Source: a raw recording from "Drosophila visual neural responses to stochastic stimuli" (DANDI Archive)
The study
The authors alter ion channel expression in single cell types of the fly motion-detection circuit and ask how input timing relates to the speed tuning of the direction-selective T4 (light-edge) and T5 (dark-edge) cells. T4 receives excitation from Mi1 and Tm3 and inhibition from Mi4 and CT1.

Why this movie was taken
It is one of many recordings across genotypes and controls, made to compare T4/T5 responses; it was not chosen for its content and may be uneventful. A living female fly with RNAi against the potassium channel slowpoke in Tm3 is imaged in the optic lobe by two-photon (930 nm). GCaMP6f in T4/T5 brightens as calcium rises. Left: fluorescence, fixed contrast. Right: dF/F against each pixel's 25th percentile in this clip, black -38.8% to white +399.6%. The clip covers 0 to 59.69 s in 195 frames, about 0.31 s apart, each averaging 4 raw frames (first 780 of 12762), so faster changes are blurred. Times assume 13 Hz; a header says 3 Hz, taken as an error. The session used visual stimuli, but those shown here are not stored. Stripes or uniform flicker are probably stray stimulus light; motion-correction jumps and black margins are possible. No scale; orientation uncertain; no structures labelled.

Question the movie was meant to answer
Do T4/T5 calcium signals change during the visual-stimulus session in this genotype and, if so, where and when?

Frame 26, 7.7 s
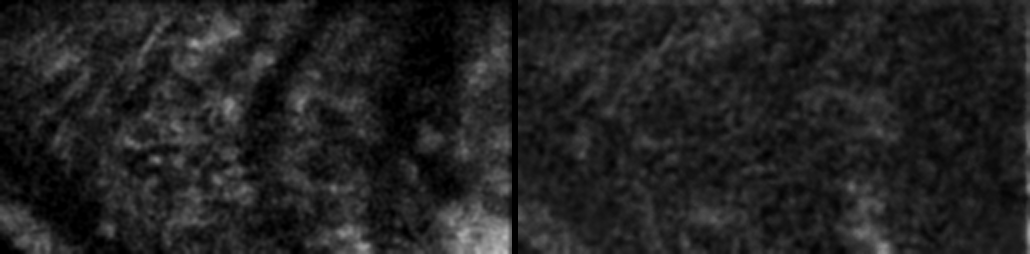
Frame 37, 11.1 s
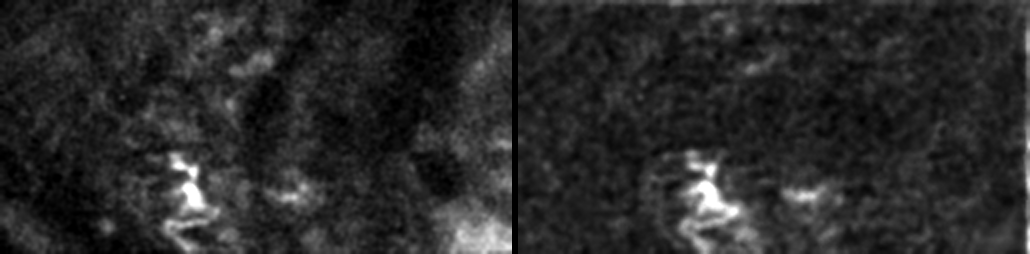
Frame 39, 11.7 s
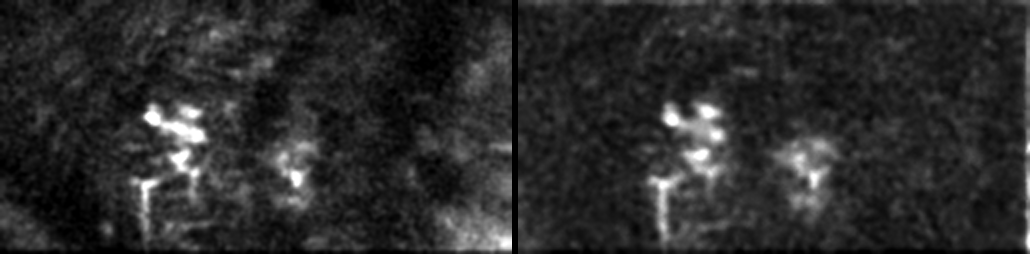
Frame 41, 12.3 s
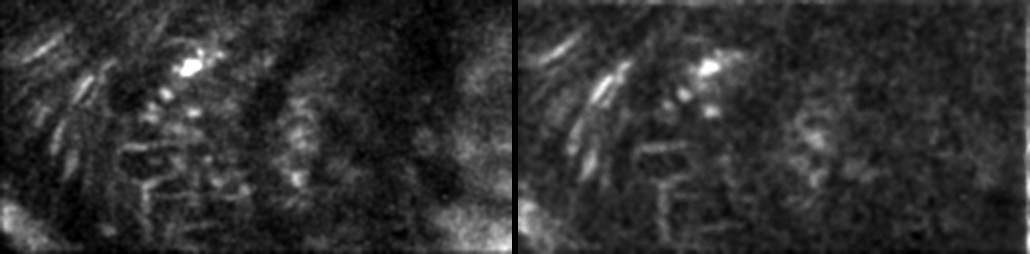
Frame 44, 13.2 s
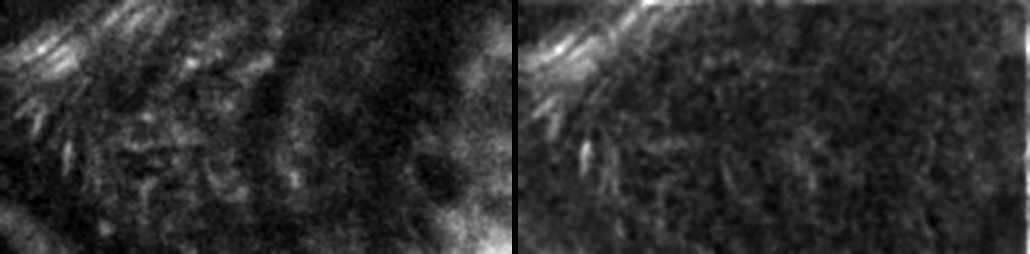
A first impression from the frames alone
Responses divide into about four parallel bands with different motion behaviour. Seen: inward waves (11-12 s, 59 s) run mainly through the interior arbors and the far border. The outward wave at 33-34 s runs through foci immediately beside the near border plus the far border. The outermost strip instead rises along most of its length within about half a second at 8, 32 and 56 s. In the 45 s wave the far border dominates while near-side sites stay weaker, reversing the balance of the 11 and 59 s waves. Established: T4/T5 terminals occupy four lobula plate layers with four preferred directions. Inference: the bands could be these layers, with the strip tuned to an axis orthogonal to the waves, so that an edge aligned with it excites the whole length together. The far border's response to both directions does not fit this simply; it may contain intermingled terminals or dendrites.

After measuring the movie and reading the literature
Neighbouring fly motion-cell zones prefer opposite sweeps
In this one fly, an inner zone of motion-detecting nerve cells responds more to sweeps in one direction and a narrow zone beside it more to the opposite direction, as the known layered motion map would predict, but the four separate bands first reported were not confirmed.

T4 and T5 cells send terminals to four lobula-plate layers, one per cardinal direction. The first reader saw about four bands and proposed those layers. Proof would need logged edge directions or subtype labels; neither exists here. The test that could be run, clustering pixels by time course, did not return four bands: clusters followed vertical position more than band, and only the strip stood apart.

The activity is real. Waves run inward at frames 36-42 and outward at 109-114 and 147-153; the strip brightens at 24-30, 103-107 and 181-187. Profiles match in raw fluorescence and drift is small.

Stray light shows one brightening/darkening cycle in all six movies, and in 5 of 6 the waves go one way for a light and dark phase, then reverse. That these are moving edges is inferred. The waves at 11, 33 and 59 s thus belong to light phases and 45 s to a dark one, so the reader's contrast mixed direction with polarity; both shift the balance.

In this fly the inner zone prefers inward sweeps for light (10 of 10 rows) and dark (8 of 10); a narrow zone by the gap prefers outward (9 and 7 of 10), though I chose it after seeing the profile, and the whole near band shows no reliable preference. Against the second inward light wave, cut by the clip's end, the inner preference is marginal. Light and dark preference maps agree in 6 of 6 movies after removing vertical trend, and a same-direction control shows none; yet in this fly 125 bins disagree in sign against 216 agreeing. Opponent layers explain the pair best, about 60%, but dendrites or T4/T5 mixture remain.

The strip's simultaneous rise holds in two of three events; at 32 s it sweeps. It rises at all three brightenings but also, more weakly on the whole, at both darkenings, correcting my earlier statement. Only 1 of 5 other movies repeats the early response. Its cause is untested.

Processing limits: four-frame averaging (0.31 s) blurs timing, so half-second claims rest on one or two frames; the 25th-percentile baseline can scale dF/F by resting brightness, but ratios of two waves at one place cancel this, and raw fluorescence agrees. Motion correction cannot easily make reversing waves. The 60 s excerpt leaves two or three waves per condition and truncates the last.

Nearest known work, PMC8769539, already shows layer-specific tuning with light and dark edges. Nothing about layering is new here; the source paper could not be opened.

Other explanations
1) Polarity adds to direction (T4/T5 mixture, about 50%, compatible with layers). For: inner/far falls from 1.33-1.64 (light inward) to 0.57 (dark inward), and 0.54 to 0.23 outward. Against as sole cause: preference agrees across polarity in 6 of 6 movies. Five waves only.
2) Left zones are T4 or T5 dendrites, not lobula plate (25%). For: dark gap, branched processes. Against T5 only: inner zone prefers light. Direction preference itself cannot exclude dendrites.
3) Strip: response to brightening, or to an edge elsewhere in view (50%), versus orthogonally tuned layer (30%). For: 3 of 3 early events at brightenings, slopes not reversing with wave direction. Against pure brightening: it sweeps at 32 s and also rises at both darkenings.
4) Overlap of time windows or different edge coverage of the field produces the preference (15%). Strip values for 109-116 are contaminated by its 103-107 event, so not used. Against: row trend removed, control repeat near zero.
5) Movement or stray light (3%): local signals in both panels, drift SD 0.6/1.1 px.

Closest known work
Nearest: PMC8769539 (passages opened). GCaMP6f in T4/T5 terminals of all four lobula-plate layers, light and dark edges in eight directions, layer-specific tuning, opponency between adjacent layers. Same: indicator, cells, edge stimuli, opposite adjacent layers. Differs: logged stimuli, many flies, cell ROIs. Nothing about direction layering is left as new here.
PMC5047565 (opened): cardinal directions activate specific lobula-plate sublayers; GCaMP5, gratings.
PMC5582866 (passages opened): layers 1-4 from frontal to posterior, citing Maisak 2013.
PMC6797552 (passages opened): T4/T5 cell bodies in lobula plate cortex, fibres crossing the strata.
PMC13211874 (passages opened): control T4/T5 hardly respond to full-field flashes; C2/C3 block makes T4 respond to light onset. What remains untested is only the strip's early response.

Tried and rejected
Clustering for four bands: not recovered. Whole near band as outward-preferring: not supported; columns at x 222-230 are outward or neutral for light but inward (-0.6 to -0.7) for dark. Far band equally bidirectional: only on average; x 310-326 prefers outward for dark (+0.6 to +1.1), and versus the cut second inward wave it prefers outward (+0.82, 8 of 8 rows). Far band as two opposite layers: centroid shifts with polarity (290.9-292.2 vs 295.5-298.6), not direction. Strip silent at darkening: wrong. Polarity as sole cause: against in 6 of 6 movies. A common left-right polarity gradient: none. Response strength as driver of the map: modest correlation in the main movie (0.36), -0.04 to 0.14 in others. rec_15982905 wave slopes: R2 0.02-0.09 in 3 of 4 events.

